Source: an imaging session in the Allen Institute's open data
# Turning a grating tips activity between shallow and deeper inhibitory cells in visual cortex

Averaged together, the 729 inhibitory neurons recorded in this patch of mouse primary visual cortex were indifferent to the orientation of a grating. Their mean activity was the same for one orientation as for the other. That average hides an exchange. One orientation favoured a group of cells about 275 µm deep, which were driven by every flash of the grating. The other favoured a group in and near layer 1, which were most active between flashes. Nine times in ten, a turn of the grating tipped the balance accordingly.

A third group, lying between them, idled for most of the hour, surged when the mouse grew restless and outdid both in the seconds after the last flash. In this mouse, which was early in training and hardly ever ran, the overall level of inhibitory activity followed fidgeting, while orientation shifted which cells supplied it.

## The circuit and the experiment

Cortical inhibition comes from several families of cells. Parvalbumin cells inhibit the cell bodies of excitatory neurons. Somatostatin cells send axons up to layer 1, where they inhibit dendrites and other interneurons. Layer 1 has its own inhibitory cells, many marked by the gene Ndnf, which act slowly on the same dendrites. VIP cells follow arousal, and they and somatostatin cells inhibit each other.

Here all these families carried the calcium indicator jGCaMP8s, with nothing to tell them apart. Every family name given to a recorded cell below is therefore a guess. Eight planes, 400 µm wide and 39 to 313 µm deep, were imaged together about 9.5 times a second in a seven-month-old male. They span roughly layers 1 to 3, so "deep" here means the bottom of that range. Activity is given as percentage change in fluorescence (ΔF/F), and differences as percentage points. The glow of surrounding axons and dendrites, the neuropil, has been subtracted unless stated otherwise.

A stationary grating appeared for 250 ms every 750 ms, 4,799 times in all. After a block of identical flashes, typically lasting 9 s, it turned by a right angle, and a prompt lick earned water. The mouse earned 35 rewards and was given 25 more free. Each orientation came in two versions, half a turn apart. These twins are pooled as "0°" and "90°" unless stated otherwise.

The mouse had only a loose hold on the task. In the first half hour it licked after 29% of changes and 11% of comparable repeats. In the second, those figures were 4% and 1%. It often twitched the wheel but sustained more than 5 cm/s for only about five seconds in total.

## Deep cells take the flash and surface cells take the gap

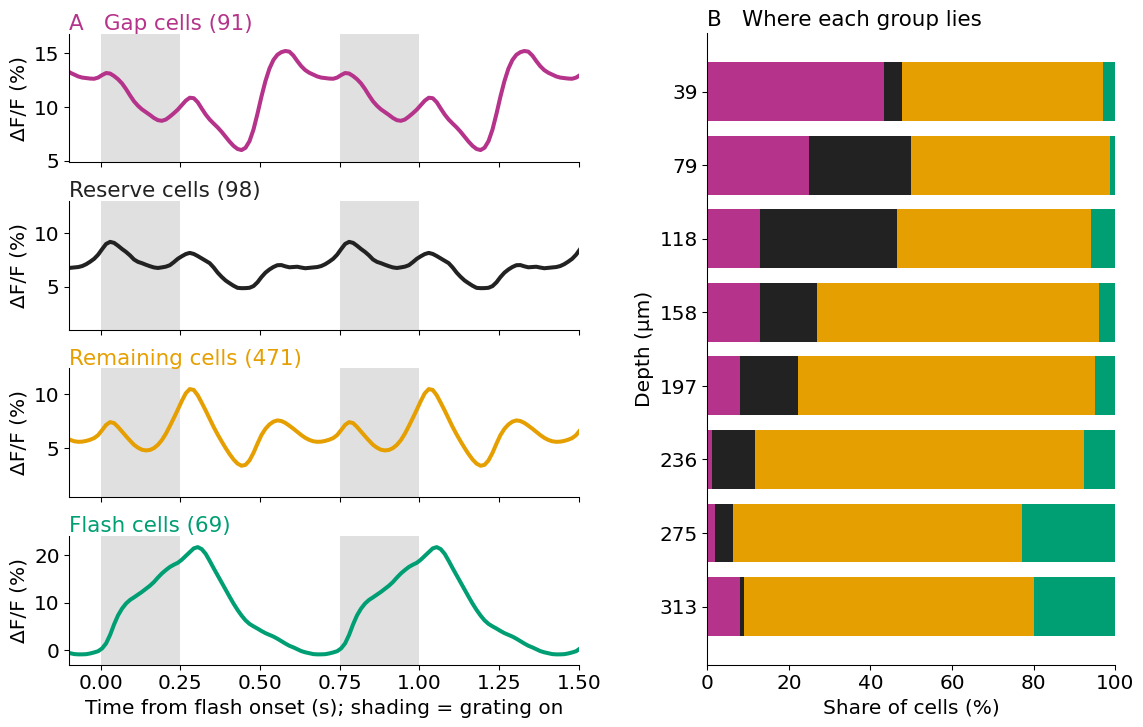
Nearly every cell followed the flashes: 693 of the 729 had a time course that repeated between the two halves of the session. They did not all follow in the same way (panel A, which draws the average cycle twice).

Sixty-nine "flash cells" climbed throughout each presentation, peaked about 300 ms after its onset and fell back, a swing of 22 points. They made up 21% of the cells in the two deepest planes and 2% of those in the two shallowest (panel B). They tired little. Their tenth response in a block was still over four fifths the size of their first.

Ninety-one "gap cells" did roughly the reverse. They sank during the flash, reached their lowest point at 440 ms and rebounded by 9 points to a peak at 580 ms, when the screen was blank. They made up 43% of the cells at 39 µm and 4% of those at 236 µm or deeper. The inverted pattern belongs to the cell bodies themselves. It was present before neuropil subtraction in 87 of the 91, while the neuropil around them was brighter during the flash.

Another 98 "reserve cells" were distinguished by rare, very large bursts. They were commonest at 118 µm, where they made up a third of the cells. The remaining 471 cells fitted none of these descriptions. The groups are best seen as arms extending from one continuous cloud, without sharp borders.

In other work, somatostatin cells respond strongly to large gratings (Bugeon and colleagues, 2022), and their responses grow as a grating becomes familiar (Hayden and colleagues, 2021). They are the natural candidates for the flash cells. Depth makes Ndnf cells the likeliest identity for the shallow gap cells.

## Orientation decides which group prevails

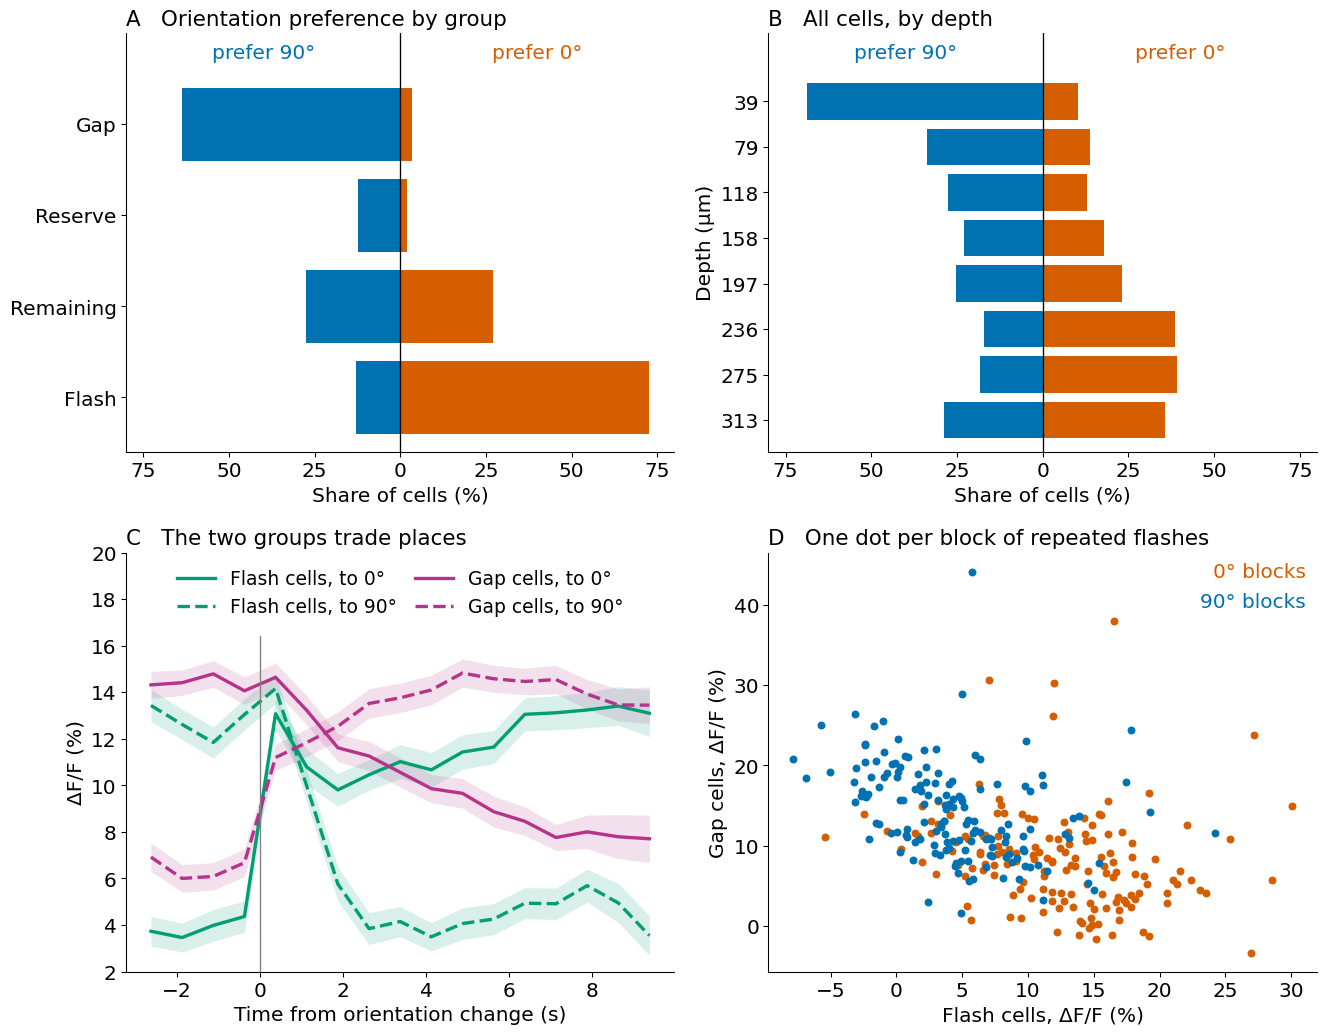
Just over half of all cells preferred one orientation, and they split almost evenly: 183 for 0° and 209 for 90°. Mean activity was 7.2% under either. Yet a cell's timing within the flash cycle predicted its side (panel A). Among flash cells, 50 preferred 0° and 9 preferred 90°. Among gap cells, 3 preferred 0° and 58 preferred 90°. The remaining cells divided 128 to 130.

The groups were defined without regard to orientation, and the bias also appears when cells are sorted by depth alone (panel B). At 39 µm, 46 of 67 cells preferred 90° and only 7 preferred 0°. At 236 and 275 µm, the cells preferring 0° outnumbered those preferring 90° by about two to one. The deepest plane was more evenly divided.

Going from 90° to 0°, flash cells rose from 4.5% to 13.3%, while gap cells fell from 13.7% to 7.5% (panel C). Gap-cell fluorescence took five to seven seconds to settle. Much of that delay may be lingering calcium, since firing estimated from the traces switched within the first flash.

The exchange was about the same size in each quarter of the hour, although the mouse largely gave up the task. It held for both twins of each orientation, and when the animal was neither moving nor licking. It was present in the uncorrected cell bodies and nearly absent from the neuropil around them.

A known connection could produce it. In auditory cortex, somatostatin cells strongly inhibit layer 1 Ndnf cells and receive much weaker inhibition in return. Stronger sounds recruit the former and suppress the latter, and silencing somatostatin output removes the suppression (Abs and colleagues, 2018). If that wiring holds here, layer 1 needs no orientation-tuned excitation of its own. Its preference for 90° could be the shadow of a deep preference for 0°. The dendrites of excitatory cells would then be inhibited under both gratings, but by different cells with different timing.

Why the deep cells favoured 0° is unknown. An innate bias, the part of the visual field they served and earlier training are all possible.

## The same balance drifts when the stimulus is constant

Even among blocks of the same orientation, high flash-cell activity went with low gap-cell activity (panel D above). With the average effect of the stimulus set aside, the two groups had a correlation of −0.16 from flash to flash, where chance gave about ±0.06. It strengthened to −0.31 while the mouse was still, and to −0.43 for activity averaged over 30 s. This is notable because both groups rose and fell with the remaining cells, at +0.41 and +0.68.

Behaviour leaned on the balance. Flash cells were relatively high just after licking, and gap cells after half a minute without a lick. But the opposition survived allowance for licking, wheel movement and time in the session (−0.37).

Three observations caution against a simple story of one group inhibiting the other. First, the opposition was slow: fluctuations faster than about five seconds were essentially unrelated (+0.05). Second, when the flashes ended and the flash cells fell quiet, gap cells rose by about 35 points on average, but 26 of the 91 fell, so release from inhibition cannot be all that drives them. Third, this result, unlike the orientation exchange, depends on removing shared background. Subtracting somewhat less neuropil erased the flash-to-flash correlation. The uncorrected signals correlated at +0.44, and turned negative (−0.30) only once the fluctuation common to the population was discounted.

A slow change in arousal that pushes the two groups in opposite directions would fit as well as a direct connection. Pupil size, which could help decide, was not available.

## Many cells beat three times per flash

The remaining cells, nearly two thirds of the population, together answered each flash with three peaks, at about 30, 280 and 550 ms (first figure). The first is too early for a visual response to have peaked, so the absolute times are probably short by a few tens of milliseconds. The spacing is secure, and corresponds to about 4 Hz. Nearly 60% of these 471 cells showed three peaks individually, and in 246 the 4 Hz rhythm was the strongest component of the response.

The middle peak was the largest, and the third came about 300 ms after the grating had gone. Between them lay a trough near 440 ms that spanned all depths. Three quarters of all cells other than flash cells reached their minimum close to that moment. The neuropil carried the same beats, just as strongly for its brightness. Some of the rhythm in the cell bodies may therefore be borrowed, but about half its size remained with the neuropil subtracted at full strength. The rhythm was about a quarter weaker during movement.

Familiar stimuli are known to evoke oscillations near 5 Hz in mouse visual cortex (Gao and colleagues, 2021), and this may be a relative. However, the population showed no clear free-running 4 Hz rhythm apart from the part locked to the flashes. The onset and offset of the grating were also themselves 250 ms apart. The most economical guess is an onset response, an offset response and a rebound from the pause that follows, perhaps reinforced by a circuit that resonates near that interval.

## Reserve cells wake in rare surges and after the last flash

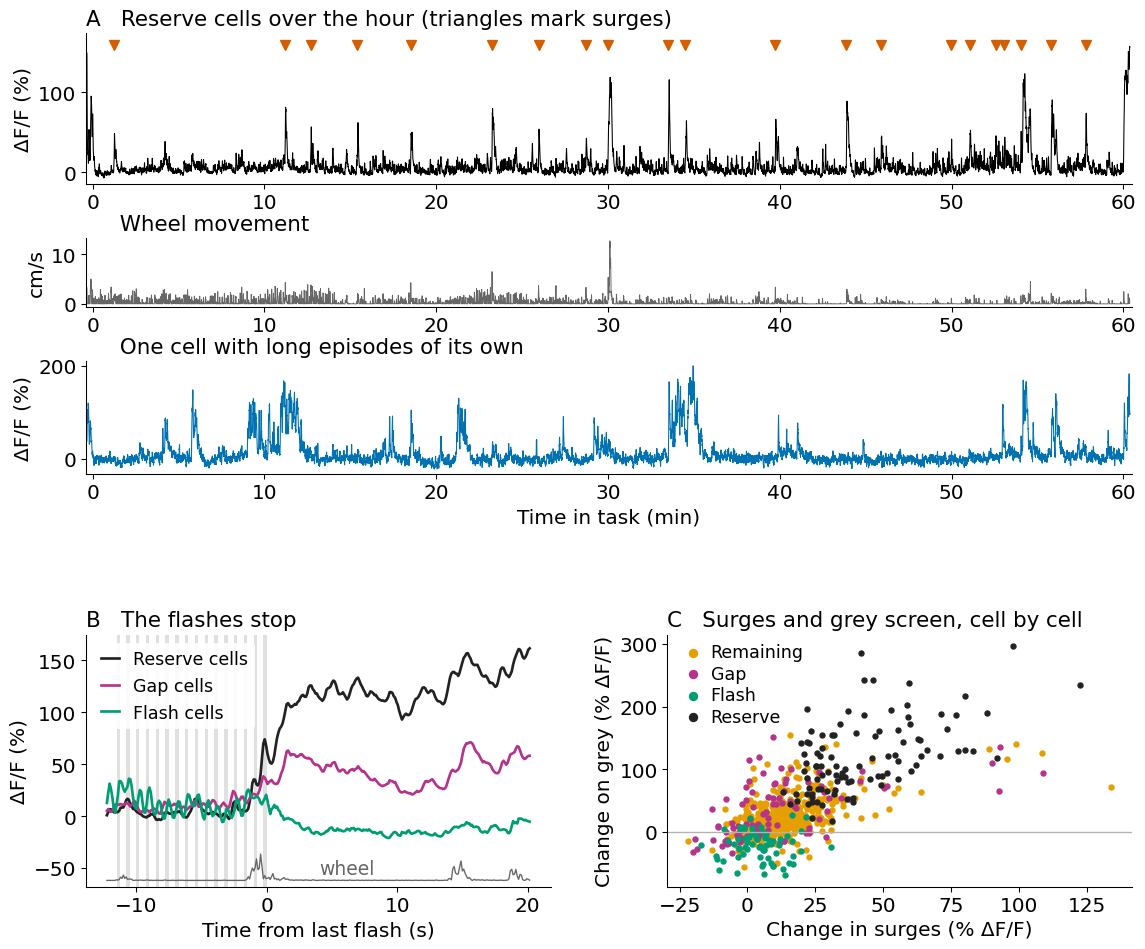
Reserve cells idled at about 5% for most of the hour. On 21 occasions they surged together above 40%, to peaks as high as 123% (panel A). A surge typically lasted 7 s, and all of them together filled 6% of the task. Membership was stable. Cells picked out by their bursts in the first half hour rose by 50 points in the surges of the second, against 13 points for other cells.

Surges went with prolonged restlessness. Reserve cells reached surge levels in 14 of the 23 wheel movements lasting over three seconds, but in only 7 of the 348 lasting a second or less. Running was unnecessary: in 20 of the 21 surges the wheel's net travel was under 6 cm. Eight surges began within 1.5 s of an orientation change, where about three would be expected, so the stimulus may sometimes have set them off.

Their strongest sustained activity came when the flashes ended and the screen stayed grey (panel B). All 98 reserve cells rose, and the group averaged 125% over the final 18 s. No equally long stretch of the task had exceeded 77%. Meanwhile 57 of the 69 flash cells fell relative to a brightening neuropil. Otherwise the episode resembled a long surge: 80% of all cells rose, and those that gained most were largely those that gained most in surges (correlation 0.68, panel C).

This happened only once, and the rise began with a fidget and a lick about a second before the last flash. Reserve cells then stayed 112 points above their usual level during 11 s in which the wheel was still. But a blank screen alone did much less. In the grey period before the task, reserve cells were up 42 points, largely around bouts of movement. In its six quiet seconds they were up only 14, flash cells were down 20, and only about a third of all cells were above their usual level.

The depth and behaviour of reserve cells suggest VIP cells, perhaps mixed with the related Sncg cells. Both are more active in aroused mice, and Sncg cells are suppressed by visual stimuli (Bugeon and colleagues, 2022). High-contrast gratings suppress many VIP cells as well (Millman and colleagues, 2020). VIP cells also ramp up when an expected image is omitted in a version of this task (Garrett and colleagues, 2020). A plausible reading is that arousal drives these cells while the train of flashes restrains them through somatostatin cells. Surprise at the ending could contribute.

Some cells stayed active far longer than any surge. One, at 197 µm, lay quiet for minutes and then entered episodes of repeated bursts lasting up to 116 s (panel A, bottom). Another at the same depth had 15 episodes longer than 20 s. The two did not keep time with each other, and over 80% of their active time fell outside the surges. Yet about 40% of their long episodes, including the longest in each cell, began within 5 s of a surge's onset, against 6% by chance. Their uncorrected fluorescence rose by 24% and 29% while the neighbouring neuropil changed by 1%. Some interneurons can go on firing after their input has ended (Suzuki and colleagues, 2014). Such a mechanism, or a slowly acting neuromodulator, might explain these cells.

## Inhibitory cells tell a grating from its half-turn twin

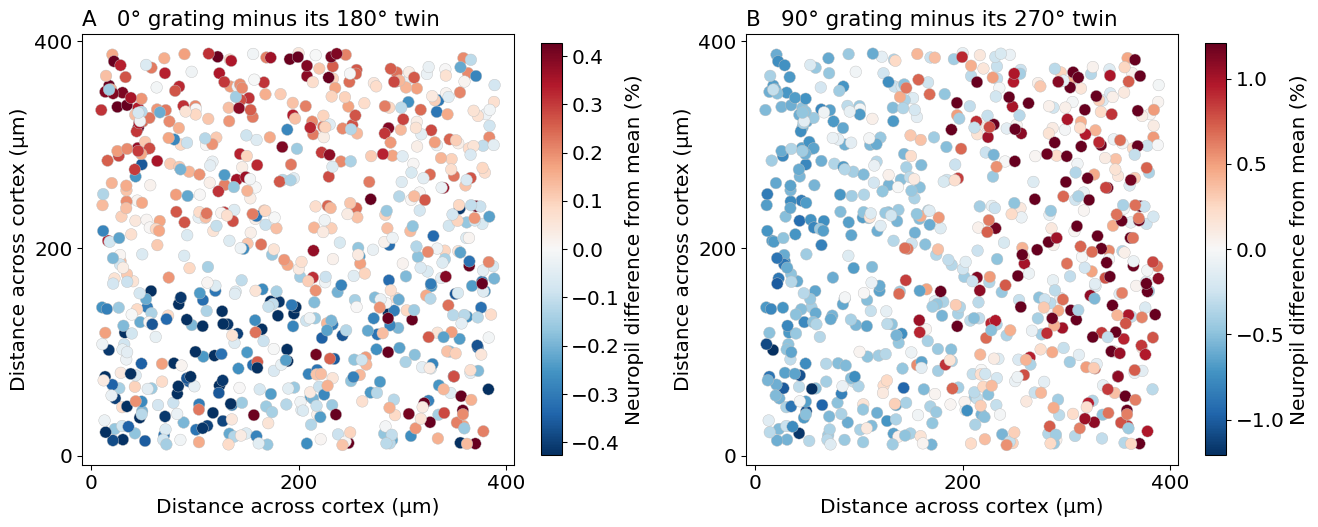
Turning a stationary grating through 180° preserves its orientation but can move its light and dark bars, as it presumably did here. The task treats such twins alike. The inhibitory cells did not: 365 of the 729 distinguished at least one pair, whereas shuffled labels yielded at most one cell. They included 57 of the 69 flash cells. Among the remaining cells, the typical difference between twins, 2.8 points, was as large as that between orientations, 2.5 points. The population identified which of the four gratings was showing on 98% of held-out flashes, helped by signal lingering from earlier flashes in the block.

The neuropil suggests why. In the figure, each dot is the neuropil around one cell, with all depths superimposed, coloured by how much more than average its rise in the first 200 ms favoured one twin. For one pair the preference changed gradually along one direction across the cortex. For the other it changed along a direction some 60° to 80° away. The gradients were small, spanning about 0.3% and 1.2% of fluorescence. Still, each could be predicted from other planes in the other half of the session, with correlations of about 0.3 and 0.6. The crossed arrangement was lost when the whole flash cycle was averaged.

Visual cortex holds a map of the visual field, so perpendicular bars should leave roughly perpendicular imprints on it. That is a plausible explanation, though receptive fields were not mapped here. Cell bodies followed the imprint only weakly (correlations of 0.18 and 0.16), and neighbours often preferred opposite twins. Each cell may sample its inputs selectively enough to keep its own sensitivity to bar position.

## Changes and rewards add little

The event that mattered for the task was a small one for these cells. A change of orientation raised mean activity by 3.1 points. On the 103 changes with no licking or wheel movement, the rise was only 1.4 points. On those trials 53 cells responded reliably more to the change than to the preceding repeat, 21 of them flash cells, and 4 responded less. Across the hour, wheel movement and licking accounted for 43% of the flash-to-flash variance in mean activity, and the gratings' identity and changes for 2%.

Water did little more than a fidget. Rewards raised flash cells by 11 points and reserve cells by about 7. Brief twitches of the wheel raised them by 12 and 7. The wheel moved at 59 of the 60 rewards, so any response to the water itself cannot be separated from movement.

The mouse's failures were not for lack of visual information in this circuit. On the 240 changes it missed, the population already signalled the new orientation on the first flash 79% of the time, against 89% on the 35 rewarded hits. The errors mostly reflect lingering signal from the old grating: judged by how activity changed at the flash, both figures were about 98%. Once orientation was allowed for, the balance between flash and gap cells just before a change did not consistently predict a lick. At this stage of learning, the limit on performance probably lay in motivation, or in linking the change to an action.

## What remains open

This one session shows inhibitory activity that is sorted by depth and redistributed between two orientations, even after the animal has largely stopped working. It does not show the connections responsible, or what excitatory cells experienced. The proposed circuit makes a direct prediction. Flash cells should prove to express somatostatin and shallow gap cells Ndnf, and silencing the former should weaken layer 1's preference for 90°.

